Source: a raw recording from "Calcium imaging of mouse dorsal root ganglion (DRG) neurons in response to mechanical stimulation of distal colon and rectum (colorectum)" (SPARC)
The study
The authors image dorsal root ganglia (DRG) from T12 to S1, kept alive ex vivo and still connected to the mouse colorectum, to characterise how colorectal sensory neurons respond to mechanical and chemical stimuli and in which ganglia they lie.

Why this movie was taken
It is one of many recordings made across ganglia, mice and stimuli, not chosen for what it shows. T12 DRG, male, 20 weeks, zymosan group. From the file name, the stimulus is mucosal shear (fluid flow along the colorectal lining); onset times are not recorded. VGLUT2 sensory neurons express GCaMP6f (brighter when calcium rises); only a small share of a ganglion's neurons serve the colon. Top: widefield fluorescence, reduced in size. Bottom: same field, aligned, showing local rise over baseline relative to surroundings (black none, white 7%), lightly smoothed; it hides field-wide changes, and movement, focus shifts or debris can light it up. 175 frames, labelled 0 to 34.8 s, one kept in 12, so brief events can be missed. The record's frame rate does not fit this file; scale unknown.

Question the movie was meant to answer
Do any neurons in this ganglion change calcium during colorectal mucosal shear, and if so which, when and how?

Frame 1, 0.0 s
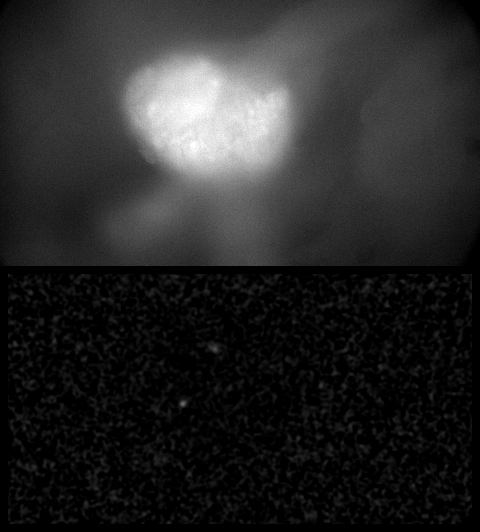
This T12 dorsal root ganglion holds the cell bodies of sensory neurons, each sending one axon branch to the periphery and another to the spinal cord. The packed, rounded somata glow through GCaMP6f in the VGLUT2 neurons, and the blurred bands leaving the ganglion are probably its nerve and roots. Resting fluorescence shows where the reporter is, not which cells are firing.

Only a few of these neurons should reach the colorectum, by way of the splanchnic nerves. Flow along the mucosa would have to deform their endings, open mechanically gated channels and trigger spikes. Spikes that reach the soma open voltage-gated calcium channels there, so a responding cell should brighten quickly and fade more slowly as calcium is cleared. Zymosan, an inflammatory agent, is used in other work to sensitise colonic afferents, but one recording cannot show that.

At the start most of the ganglion is at baseline. Two small spots stand slightly above it, one in the lower part of the ganglion and a fainter one near the notch in its upper margin. The compact lower spot could be a soma with raised calcium, from spontaneous firing or a stimulus already under way. The fainter one lies by a sharp brightness edge, where slight movement could mimic a rise.

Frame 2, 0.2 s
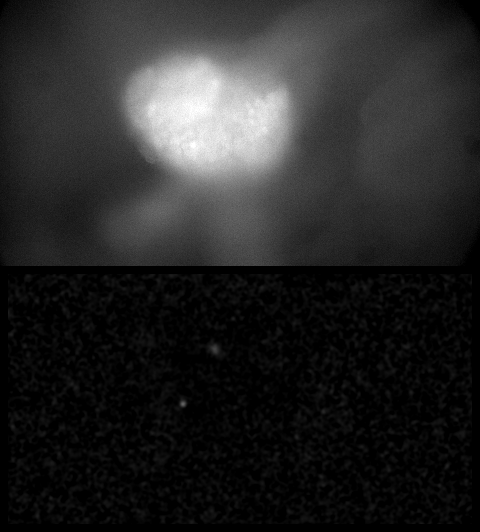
The ganglion's activity pattern has not visibly changed: no further neuron rises above baseline, so there is no sign yet of newly recruited afferents. The same two spots stay slightly raised, in the same places and at about the same level.

Their persistence makes random camera noise an unlikely cause. The lower one remains compact and round, as expected if a single soma holds raised calcium. GCaMP6f and somatic calcium clearance usually take a good fraction of a second or longer to decay, so a steady signal over this short step fits either continued firing or the slow tail of an earlier burst. The spot near the notch is more diffuse, perhaps a neuron deeper in the tissue, but a small lasting shift at that brightness edge would look similar. Since both were raised from the first frame, neither can be tied to the onset of shear.

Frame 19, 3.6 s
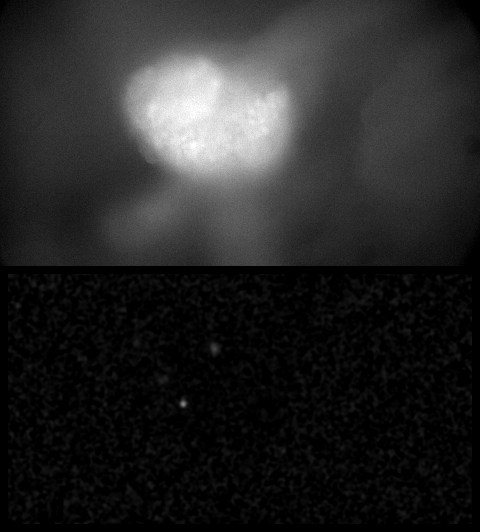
The compact lower spot behaves like one small neuron firing intermittently, while the rest of the ganglion stays quiet. Its signal roughly halves, from about 2.5% to 1.3% by 2.0 s, then more than doubles to 3.0% within 0.6 s and ends near 3.2%. This weakens my earlier idea that it was the tail of a single burst, because calcium being cleared without new entry should keep falling. A fresh group of spikes that reopened its calcium channels would explain the quick recovery. The somata around it keep a nearly constant contrast, so a focus change is a poor explanation for swings this large in one cell.

The spot by the notch stays diffuse and nearly constant, with no rise or decay to mark a spike burst, so a lasting small displacement at that edge remains as plausible as a steadily active neuron. A very faint patch between the two, toward the ganglion's outer side, is barely above noise at 3.6 s and would have to persist or grow to count as another cell responding. Since the lower cell was active from the first frame, nothing here yet looks like the onset of a response to shear.

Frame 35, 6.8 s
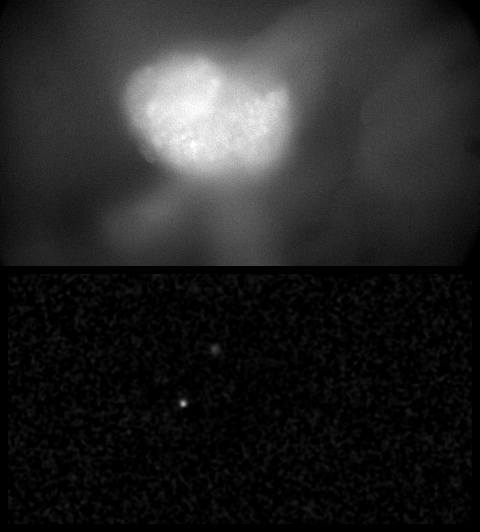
The lower neuron remains the only cell visibly changing its calcium. Its signal climbs to about 4.6% by 4.8 to 5.0 s, nearly halves by 6.2 s and is back to about 4.3% at 6.8 s. Intermittent firing would do this, with spikes refilling the cytoplasm with calcium and pumps clearing it between bursts. Neighbouring somata do not swing with it, which argues against a change of focus.

At 5.0 s the whole ganglion, almost still until then, shifts slightly and begins to jitter. Fluid starting to run through the attached colorectum could tug on the preparation like this, and shear and distension recordings from the same ganglion show a similar shift at 5 to 6 s, so this probably marks the start of the stimulus. The lower neuron was already swinging before it, so its activity did not begin with flow. No other neuron is recruited in the next 1.8 s, although in another shear recording at a different depth of this ganglion one neuron brightened strongly within about half a second of the shift.

The faint patch toward the outer side fades by about 5.0 s and returns weakly near 5.8 s, too close to noise to count as another active cell. The spot by the notch holds nearly steady, with no calcium transient.

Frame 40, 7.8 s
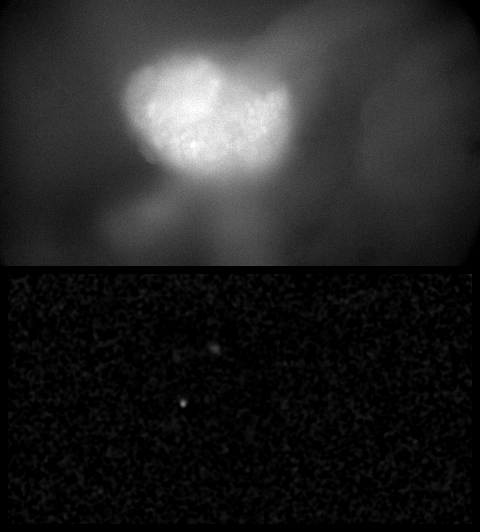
The lower neuron is clearing calcium after its latest rise, and no other neuron is recruited. Its signal peaks near 4.5% at 7.0 s and falls by about a third, to 3.1%, at 7.8 s. A lull in firing could do this, with pumps and exchangers lowering calcium while the channels stay shut. The spot stays compact and in place as it dims, as expected for a fixed soma.

The ganglion keeps jittering slightly, so flow, if that is what moves it, has probably now run for almost 3 s. The fall in the lower cell does not follow those movements, which change direction from one moment to the next while its signal declines smoothly.

A faint patch just above noise appears at 7.8 s, but nearer the notch than the earlier one toward the outer side, so it is not a recurrence of the same signal. It is too weak to call a neuron. The diffuse spot near the notch stays essentially steady, again without a transient.

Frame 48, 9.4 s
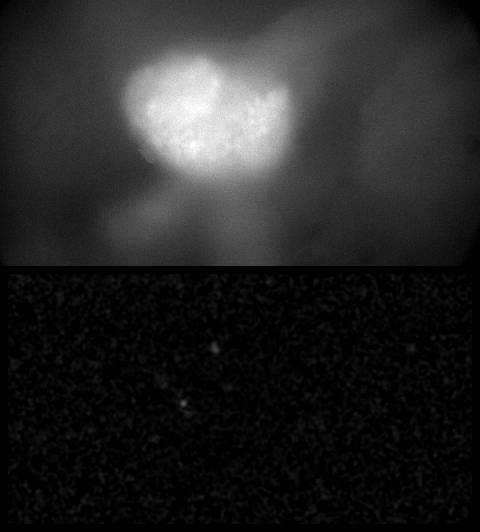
The lower neuron continues to lose calcium, and still no neuron responds distinctly during the probable flow. Its signal falls from about 3.3% at 8.2 s to 2.1% at 9.4 s. With the preceding peak, this makes a quick rise followed by a fall lasting more than 2 s, the profile expected when a burst of spikes loads the soma and pumps and exchangers then clear it. The surrounding somata keep their contrast, so a focus change is unlikely to explain the fade.

Several weaker changes accompany it. A faint signal, under 1%, appears right beside the lower cell on the side facing the lower margin. It could be a neighbouring neuron starting to take up calcium, or part of the same cell. Haze also appears on the outer side, and the diffuse spot by the notch becomes very slightly stronger. A similarly faint speck at 9.4 s lies well outside the ganglion, where no DRG somata are expected, so signals this weak need not be neuronal.

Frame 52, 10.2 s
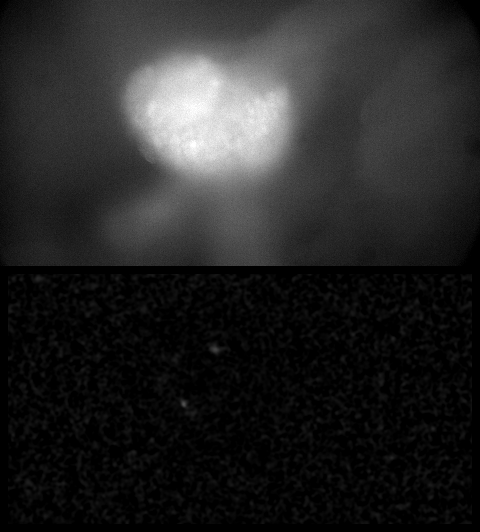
The lower neuron has settled near its lowest level since about 2 s, and no other cell shows a calcium transient. Its signal eases from 2.1% to about 1.8%, so calcium entry and clearance are close to balanced, with clearance slightly ahead.

The faint signal beside it weakens gradually, from about 0.9% at 9.4 s to 0.6% at 10.2 s. A neighbouring neuron losing a little calcium could look like this, but it barely exceeds the noise. The haze toward the outer side changes shape without growing, which gives no support for a fixed active soma there.

Somata in the lobe beyond the notch keep their contrast, so there is no independent sign of a focus change. The spot by the notch keeps its strength but broadens sideways, as a shifting edge might, while the speck outside the ganglion is gone by 9.8 s. The tissue is still jittering, so the probable flow continues without recruiting a neuron here.

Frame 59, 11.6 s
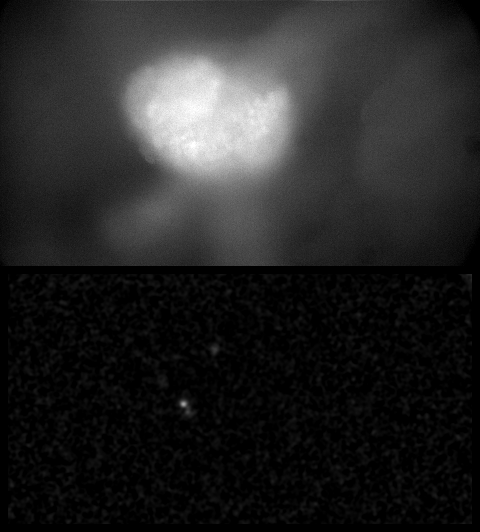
The lower neuron has probably fired another group of spikes. Its signal nearly doubles from 1.8% at 10.2 s to 3.5% by 10.8 s, then creeps up to 4.0% by 11.6 s. Most of the rise thus takes about half a second, as expected when spikes let calcium in faster than pumps and exchangers remove it, and the slower creep suggests that firing continues. It resembles the same cell's rise after 6.2 s.

The signal beside it almost vanishes at 11.0 s and then rises to about 1.6% by 11.6 s. A neighbouring neuron starting to fire could do this, or a second part of the same cell.

The spot by the notch does not rise in step and the surrounding somata keep their contrast, so these increases are local. Faint haze toward the outer side persists near noise. The lower cell is now very probably an active neuron. Because its bursts began before the tissue started to move at 5.0 s, spontaneous firing explains it at least as well as shear.

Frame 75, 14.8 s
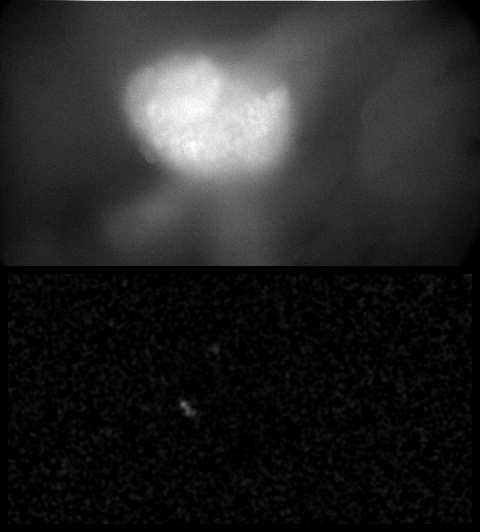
The lower neuron holds its calcium high until about 13.0 s and then starts to lose it, while the signal beside it gains slightly. The first falls from about 3.9% to 2.8% by 14.8 s, and the second, after climbing to about 1.9% by 12.0 s, reaches 2.1%, so the two approach each other. If both are somata, clearance is overtaking calcium entry in one while entry roughly balances clearance in its neighbour. Part of one cell replacing another in focus would look similar, but the surrounding somata keep their contrast. The second signal is broader and curved, which could be cytoplasm around a dark nucleus or the edge of a cell, so its identity is less secure.

The patch toward the outer side stays in the same place, reaches about 1% near 14.2 s and fades to near noise at 14.8 s. This persistence makes a fixed, weakly active soma possible there. The spot by the notch is slightly weaker than at the start.

Activity is confined to a few cells, and after almost 10 s of probable flow no clear response to shear has emerged.

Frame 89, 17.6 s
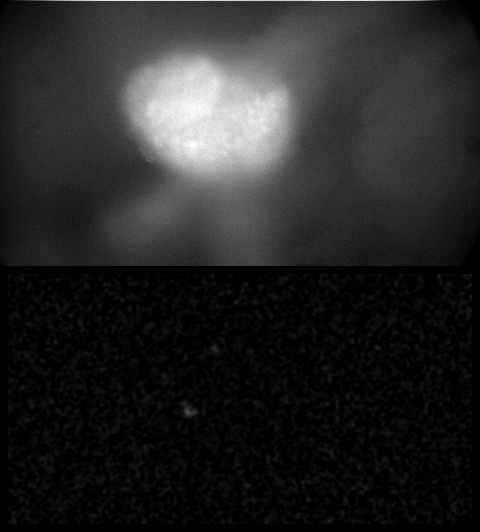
The lower neuron is falling silent while its neighbour stays active. Of the paired signals, the one farther from the lower margin drops from 2.8% to 0.8% between 14.8 and 17.6 s, without the rebound that ended its earlier dips. It has probably slowed or stopped firing, so its pumps and exchangers outpace calcium entry. The other holds at about 2.1% and now dominates, as if entry there still balances clearance. Such unequal behaviour in touching signals favours two separate cells.

A focus change is an unlikely cause, because the many other somata in the ganglion keep their contrast over the same interval. The spot by the notch is a little weaker, with no preceding rise, continuing a very slow decline. The patch toward the outer side has not clearly returned, weakening the case for a persistently active soma there. The tissue still jitters, so flow is probably continuing, yet nothing has the abrupt onset expected of a new response to it.

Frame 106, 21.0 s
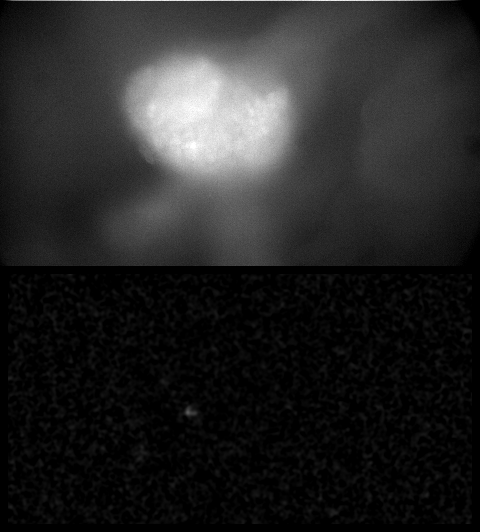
The original lower neuron has returned to baseline, leaving its neighbour as the only clear signal in the ganglion. The first cell is within noise from about 19 s, so its calcium has been cleared and it has probably stopped firing. The surviving signal, the curved one nearer the lower margin, keeps a steady level of about 2%. Continued low-rate firing could balance calcium entry against clearance there, although a lasting offset from baseline would also persist.

The spot by the notch continues its slow decline, from about 1% to near 0.5%, close to noise. It has faded smoothly since the start without any transient, which suits gradual drift or bleaching at that brightness edge better than a neuron that stopped firing. No change in the contrast of other somata points to a sudden loss of focus.

A faint patch near the notch reaches about 0.8% at 19.4 s and then fades, too weak to count as a transient. No neuron has been recruited, so after some 16 s of probable flow no response to shear is evident.

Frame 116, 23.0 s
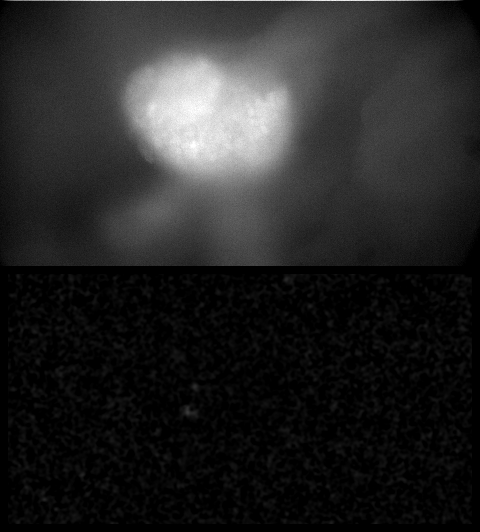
The one signal still clear in the lower ganglion is losing strength rather than being driven harder, while another starts to rise deeper in. The curved signal beside the now silent lower neuron holds near 2.2% until about 21.4 s, then falls to 1.4% by 23.0 s. If this is a soma, its firing has probably slowed, so pumps and exchangers now remove calcium slightly faster than channels admit it.

A second spot, deeper within the ganglion, emerges from noise at about 22.2 s and reaches 1.1% at 23.0 s. It is compact and could be a neuron beginning to take up calcium, although it has no abrupt onset.

Other somata keep their contrast, so a change of focus does not readily explain one signal fading as the other grows. The spot by the notch has slipped into noise, ending its slow decline. The tissue still jitters, so flow is probably still running, but no distinct response to shear is evident.

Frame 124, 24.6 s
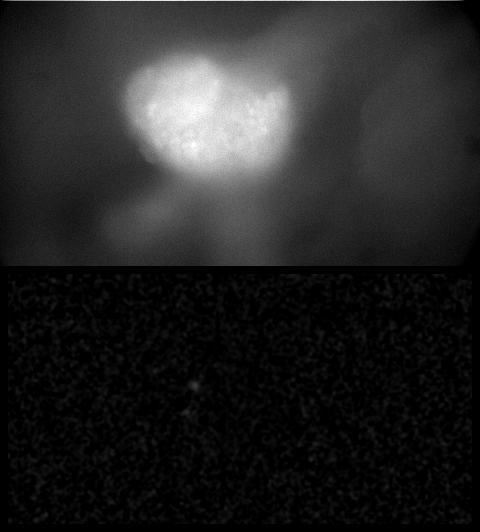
Calcium is building up slowly in the deeper candidate, and a new cell on the ganglion margin, on the side away from the lobe beyond the notch, shows a first, small rise. The marginal signal appears at 23.2 s, reaches about 1% at 23.4 to 23.6 s and sinks back toward noise by 24.4 s. A few spikes, with the calcium they admit soon cleared, would fit, though the event is only a little above noise.

The deeper spot strengthens from 1.1% at 23.0 s to about 1.5% and stays compact and fixed in place, so it is now clear of the noise. Its rise is slow for a synchronous volley, because GCaMP6f reports a spike burst within a fraction of a second; gradually accumulating calcium would fit better. The curved lower signal meanwhile fades to about 1%. A local shift could still contribute, particularly as the deeper spot lies near the edge of a brighter region, but the contrast of other somata is steady.

No wider recruitment accompanies these changes, and a link to shear cannot be established.

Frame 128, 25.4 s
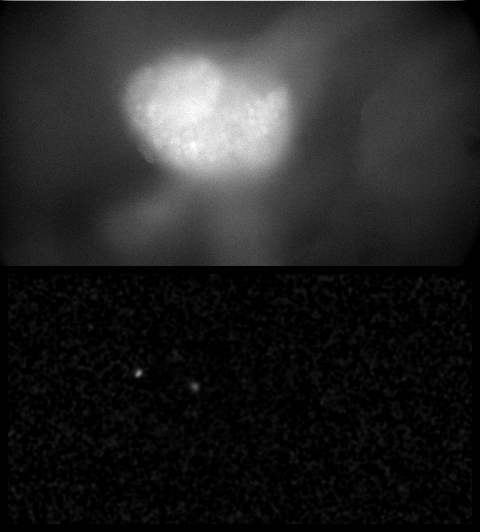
The marginal neuron that flickered at about 23.4 s has probably now fired in earnest. Its signal is barely detectable at 25.0 s, clear at 25.2 s and, at about 3.6%, the strongest in the ganglion by 25.4 s. This is the steepest onset so far, and it fits spikes reaching the soma, opening voltage-gated calcium channels and letting calcium enter faster than pumps remove it. It is confined to one compact spot among small somata, with no matching jump elsewhere.

The other somata along that margin show no lasting change in contrast, so a cell merely coming into focus is unlikely. A continued climb followed by a slower fall would favour a calcium transient.

The deeper candidate strengthens to about 2%, while the curved lower signal fades to near noise. If the tissue jitter since 5.0 s does reflect flow, this cell fires about 20 s into it, late for a simple response to shear beginning. Delayed recruitment, spontaneous firing, or a neuron serving another tissue all remain possible.

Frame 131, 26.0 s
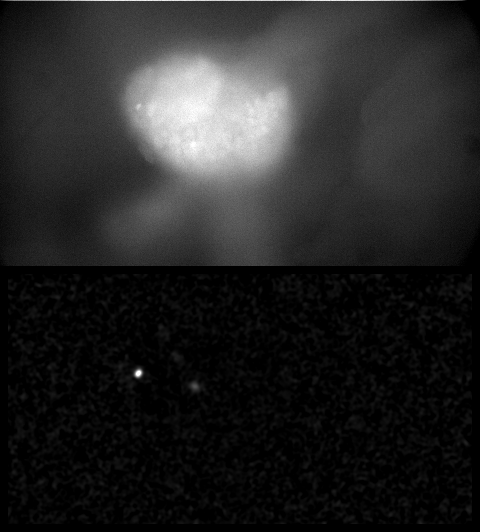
The neuron at the ganglion margin is firing, and calcium has accumulated steeply in its soma. Its signal climbs from 25.4 to 25.8 s and stays at the display maximum of 7% at 26.0 s. In the raw fluorescence, relative to its surroundings, it is about 17% above its resting level at 25.8 s and about 15% at 26.0 s, so the steepest part of the rise has ended. A rise lasting most of a second fits a train of spikes better than a single one, each reopening calcium channels before pumps clear the last load.

The cell now stands out as a small, fixed bright soma, while the other somata along the margin keep their usual contrast. A focus change should have altered them too, so it can be set aside.

Its neighbours do not join in, and the deeper candidate stays weak and roughly steady, so the abrupt activity is confined to one neuron. That sparseness suits a colonic afferent, but spontaneous firing remains possible.

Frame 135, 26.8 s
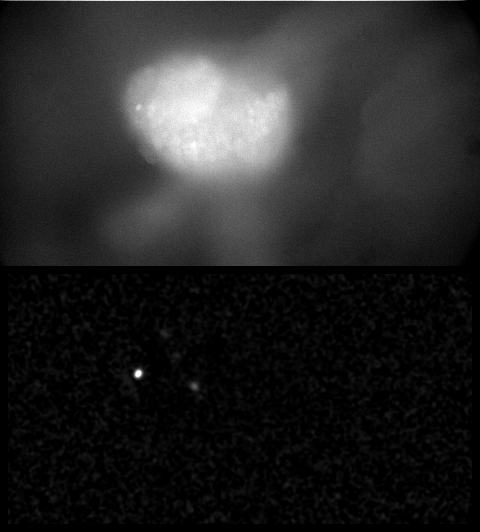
The marginal neuron is still loading calcium rather than clearing it, so it is probably still firing. Its signal exceeds the 7% display maximum throughout, and its raw fluorescence grows from about 15% above rest at 26.0 s to about 20% at 26.8 s. About 1.6 s after onset, a brief burst would probably have begun to fade, so continued spikes reopening calcium channels is the simplest explanation, with calcium released from internal stores a possible addition.

The tissue stops jittering at about 26.8 s, after some 22 s. If that movement came from fluid running through the colorectum, flow has probably just ended, and this neuron's calcium rose only in its last two seconds.

The soma remains small, bright and fixed in place, and its immediate neighbours stay at baseline. The deeper candidate creeps up slightly, so the marginal cell is not driving it in any abrupt way. Of two faint patches closer to the notch, the one nearer the upper margin grows to about 1% and the other stays near noise.

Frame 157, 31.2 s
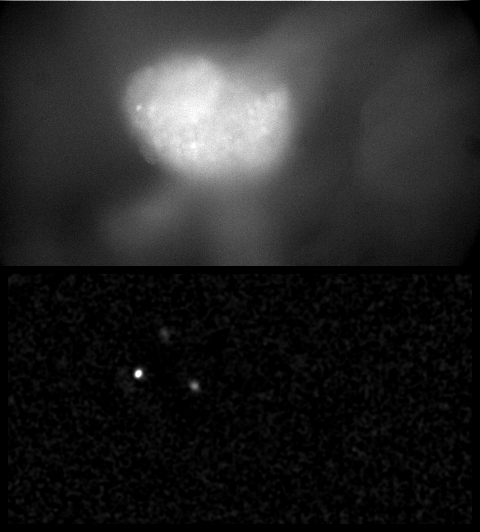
The marginal neuron keeps its calcium raised for the whole interval and is probably still firing. Its raw fluorescence reaches a peak of about 23% above rest near 28 s and slips only to about 21% by 31.2 s, roughly 6 s after onset. In mouse colorectal DRG preparations GCaMP6f resolves single spikes at up to 4 Hz (PMC6513768), so a single brief burst should have faded by now. Ongoing spikes that keep reopening calcium channels would explain the plateau, although slow clearance in this cell remains possible.

The tissue has been still since about 26.8 s. If that marks the end of flow, firing outlasts the stimulus by more than 4 s. In other work colonic mucosal afferents are usually silent at rest and answer light stroking with a brief burst (PMC6288476), so this discharge is not typical of that class; after-discharge or spontaneous firing would fit.

The deeper candidate brightens steadily from about 2.3% to 3.3% in the same place, so calcium is probably building up in a second neuron more slowly. The patch nearer the upper margin grows to about 1.6%, while its companion is lost. Neither has an abrupt onset, so only the marginal cell shows a clear new transient.

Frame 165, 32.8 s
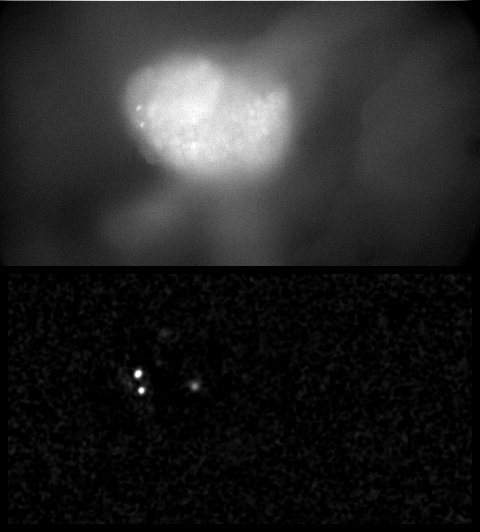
A second neuron has begun to fire beside the first on the same margin. Its signal is barely detectable from about 31.4 s, clear at 32.0 s and close to the display maximum by 32.6 to 32.8 s, and a new small bright soma appears there in the raw fluorescence. A climb over about a second again fits a spike train loading calcium faster than pumps remove it. The first cell stays saturated and fixed, so a shift of that cell cannot explain the new one, and the dark gap between them argues for separate somata.

The roughly 6.5 s lag rules out one synchronous volley. This onset also comes about 5 s after the tissue stopped jittering, so if that marked the end of flow, direct activation by shear is unlikely. In a distension recording from the same ganglion, a soma at this position already has raised calcium in the first frames, before the tissue shifts, which suggests a cell that can fire spontaneously. Cross-excitation between neighbouring DRG neurons is known from other work, but is only a guess here.

The deeper candidate holds at about 3.4% and the upper patch dims slightly, so neither joins this onset.

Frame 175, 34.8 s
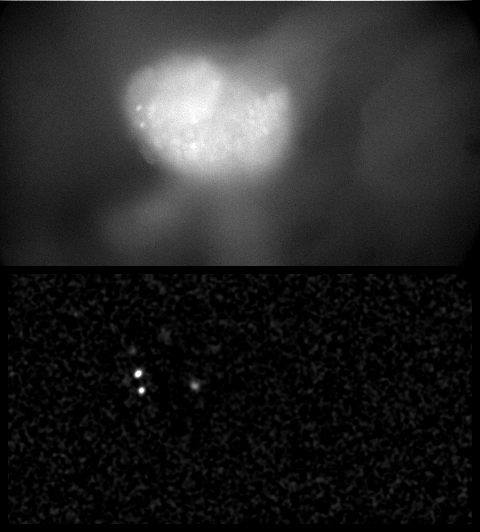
Both marginal neurons keep their calcium high to the end of the recording and are probably still firing. The first, nearly 10 s past its onset, has slipped only slightly from its peak and stays about 20% above rest in the raw fluorescence. The second peaks at about 20% near 33.0 s, falls to about 15% by 33.8 s and recovers to about 18% at 34.8 s. That partial fall and return suggests a pause or slowing of firing, during which pumps gained on calcium entry, followed by more spikes. It also shows that this soma can lose calcium within a second, which favours continued firing over slow clearance. Neither cell returns to baseline.

The deeper candidate ends at about 3.7%, after a slow climb with no abrupt step. A faint patch beside the first cell, toward the upper margin, appears at about 33.6 s and grows to about 1.6%. It may be a further neuron starting to fire, but background noise is higher in the last frame and the recording ends too soon to tell.

Overall, two neighbouring neurons show strong, sustained calcium rises, starting at about 25 and 32 s. If the tissue jitter from about 5 to 27 s marks flow, one began near its end and the other after it, so spontaneous or delayed firing fits them better than direct activation by shear, though neither cause is proved.

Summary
This T12 ganglion houses the somata of sensory neurons, and spikes arriving from their peripheral endings open voltage-gated calcium channels in the soma, brightening GCaMP6f in VGLUT2 neurons. Mucosal flow would have to deform colonic endings to start those spikes. One small neuron in the lower ganglion was active from the first frame: its signal swung between about 1.3% and 4.6% with quick rises and slower falls, then returned to baseline by about 19 s. A weaker signal beside it rose at about 11 s and faded after 21 s. The ganglion shifted at 5.0 s and jittered until about 26.8 s, probably because fluid was running through the attached colorectum. A small soma on the margin away from the notched lobe rose slightly at 23.4 s and strongly from 25.2 s, to about 23% above rest near 28 s. A second soma on that margin rose from 31.4 to 32.0 s to about 20%, dipped and partly recovered. Both stayed high to 34.8 s, probably through continued firing. A deeper candidate climbed slowly from about 22 s to 3.7%.

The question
The movie answers this partly. Three neurons very probably change calcium: the lower one from the start to about 19 s (compare 4.8 and 19.8 s), and two marginal ones from about 25.2 s (compare 17.6 and 26.0 s) and 32.0 s (34.8 s). The other somata keep a steady contrast, so focus change does not explain them. The neighbour of the lower cell and the deeper candidate are less certain, and brief events could be missed. None is shown to respond to shear. If the tissue jitter marks flow, the lower cell was active before it, the first marginal cell began about 20 s into it and the second about 5 s after it ended. This timing weakens the case for direct activation by shear, but the stimulus record is missing, nothing shows that these cells supply the colon, and times depend on an uncertain frame rate.

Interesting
1. The tissue movement may be a hidden stimulus marker. Other shear recordings show similar shifts at about 5 and 27 s, and in one from another depth of this ganglion a neuron brightened within about half a second of the first shift and returned to baseline about 2 s after the last. No cell here shows that pattern. Confidence that the movement marks flow is moderate; the pump log would settle it.

2. The second marginal neuron may be spontaneously active. In a distension recording of the same ganglion, a soma at its position has raised calcium from the first frame, before the tissue shifts. Colonic inflammation increases spontaneous spikes in mouse DRG neurons (PMC4602093, with a different irritant), so zymosan could contribute, but one mouse cannot show it. No-flow recordings from zymosan and saline mice would test this.

3. The two marginal neurons lie close together and start about 6.5 s apart. Cross-excitation through satellite glia is possible: glial coupling rises in inflamed ganglia (PMC4602093). Chance or a shared target would also fit, and confidence is low with two cells. Repeats with gap-junction blockers, and retrograde tracing from the colon, would help separate these.

4. Both hold a plateau, the first for nearly 10 s. I favour continued firing, because GCaMP6f clears quickly in these neurons (PMC6513768) and the second cell fell and recovered within about 2 s. Mucosal afferents usually give only a brief burst (PMC6288476), so these may be another class. Axonal spike recording and nerve block would show whether the spikes come from the colon.

